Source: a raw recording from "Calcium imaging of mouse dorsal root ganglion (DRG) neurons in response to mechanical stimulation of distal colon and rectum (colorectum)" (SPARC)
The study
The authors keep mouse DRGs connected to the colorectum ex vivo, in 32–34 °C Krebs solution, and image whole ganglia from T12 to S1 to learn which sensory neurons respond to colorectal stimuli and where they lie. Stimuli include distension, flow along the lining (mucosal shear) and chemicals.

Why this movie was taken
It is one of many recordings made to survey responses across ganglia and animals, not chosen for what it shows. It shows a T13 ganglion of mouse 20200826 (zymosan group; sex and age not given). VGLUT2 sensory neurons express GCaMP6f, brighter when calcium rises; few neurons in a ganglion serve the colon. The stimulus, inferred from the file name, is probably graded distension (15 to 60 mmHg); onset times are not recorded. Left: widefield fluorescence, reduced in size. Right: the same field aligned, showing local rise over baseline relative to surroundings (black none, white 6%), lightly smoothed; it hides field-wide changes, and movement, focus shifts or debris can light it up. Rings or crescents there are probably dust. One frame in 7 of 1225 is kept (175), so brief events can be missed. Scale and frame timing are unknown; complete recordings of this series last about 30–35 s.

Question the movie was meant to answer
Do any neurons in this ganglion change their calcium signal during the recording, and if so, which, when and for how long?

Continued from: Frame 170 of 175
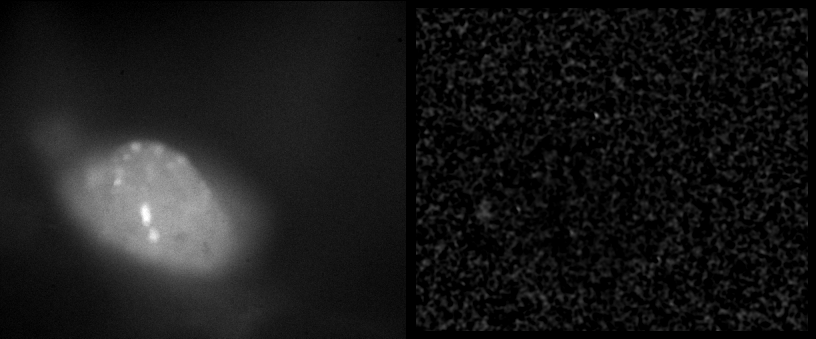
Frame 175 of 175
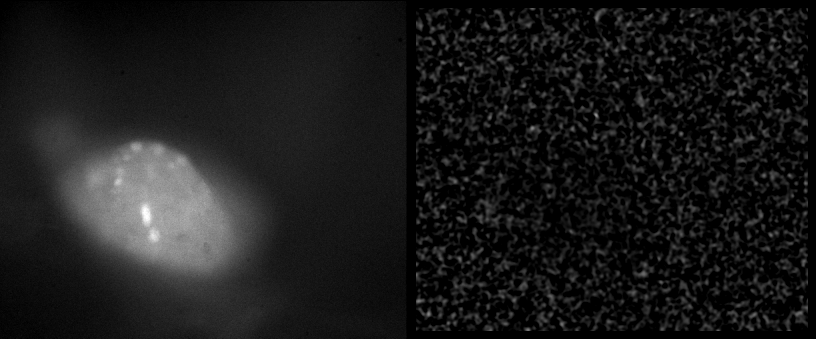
The ganglion ends the recording near rest, with the flank patch unproven. It holds its level from frame 170 to 174 without the climb of a spike train and is too broad and slow to count as a single firing soma. The noise rises across the whole field at frame 175, including outside the tissue, so nothing can be read from that frame.

Overall, two neurons responded convincingly. The first was raised from frame 8 to about 36, or roughly 5 s if the recording has the usual length. The cell beside the brightest standing spot was raised from frame 28 to about 66, roughly 7 s, with a second burst at frames 57–58. The weak upper cell rose at frames 28–35 and again at 43–46.

Few active cells among many silent ones suits sparse colonic innervation. The tissue shifted four times, at frames 8, 41, 74 and 107, probably with four pressure steps. Only the first neuron's onset coincided with a shift, and it ignored the later three. The second started and stopped out of step with them. A driven, strongly adapting afferent and spontaneous bursts therefore both remain possible, and no effect of zymosan can be shown.

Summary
This T13 ganglion houses the cell bodies of VGLUT2 sensory neurons, a few of which probably supply the colorectum. When a soma receives spikes from its peripheral ending, voltage-gated channels admit calcium and GCaMP6f brightens. The signal then fades as pumps and stores remove that calcium.

The ganglion began quiet. One neuron's calcium rose from frame 8, held about 14% above rest until frame 26 and was back at baseline by frame 36, roughly 5–6 s if the recording has the usual length. As it faded, a neuron beside the brightest standing spot rose from frame 28, held until frame 50, fired briefly again at frames 57–58 and was quiet by about frame 66. A third, weak cell toward the upper margin rose at frames 28–35 and again at 43–46.

No clear response followed for about 20 s. The ganglion was displaced slightly four times, from frames 8, 41, 74 and 107, for about 25 frames each. Other distension recordings move at several of the same times, so these probably mark the pressure steps. The last two recruited no visible neuron. A broad, slow flank signal never became an established response.

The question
Yes. Two neurons changed their calcium convincingly: the first from frames 8 to 36 (rise and hold at 10 and 18, clearance at 28 and 33), the second from frames 28 to about 66 (see 33, 40, 54 and 58). The second site abuts a very bright spot, but it is soma-sized and didn't follow the tissue's shifts, so movement is an unlikely cause. The weak upper cell is a probable third (around frames 31 and 44). The flank patch is unproven. Sampling could miss brief events. Onset times were not recorded, but the displacements probably reveal them. Only the first neuron's onset matches one, and it didn't respond to the next three, so neither strong response can be firmly assigned to distension, nor any cell identified as colonic.

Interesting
First, the first neuron began firing in the very frame of the first displacement, adapted before it ended and then ignored three more. In other work, low-threshold muscular afferents respond at every pressure step (PMC6513768), and mesenteric afferents often adapt rapidly (PMC6288476). A desensitising or traction-sensitive afferent, or a chance match, could explain it. Confidence in the timing is high; in a causal link, low. Repeated ramps in ascending and descending order, with pressure recorded, then nerve block, would test it.

Second, the second neuron rose late in the first displacement, held through the return and the next shift, and fired again mid-step. That suits ongoing or spontaneous discharge better than load-locked firing. Confidence is moderate. Recording without any stimulus, and after local anaesthetic on the nerve, would separate these.

Third, the strongest displacement (frames 107–131) visibly recruited no neuron, suggesting that tugging the ganglion doesn't by itself load these somata and that few distension afferents lie in this focal plane. Confidence is high for movement and low for insensitivity, since sparse spikes could be missed. Controlled displacement of the ganglion, with and without gut distension, and imaging at several depths would test it.

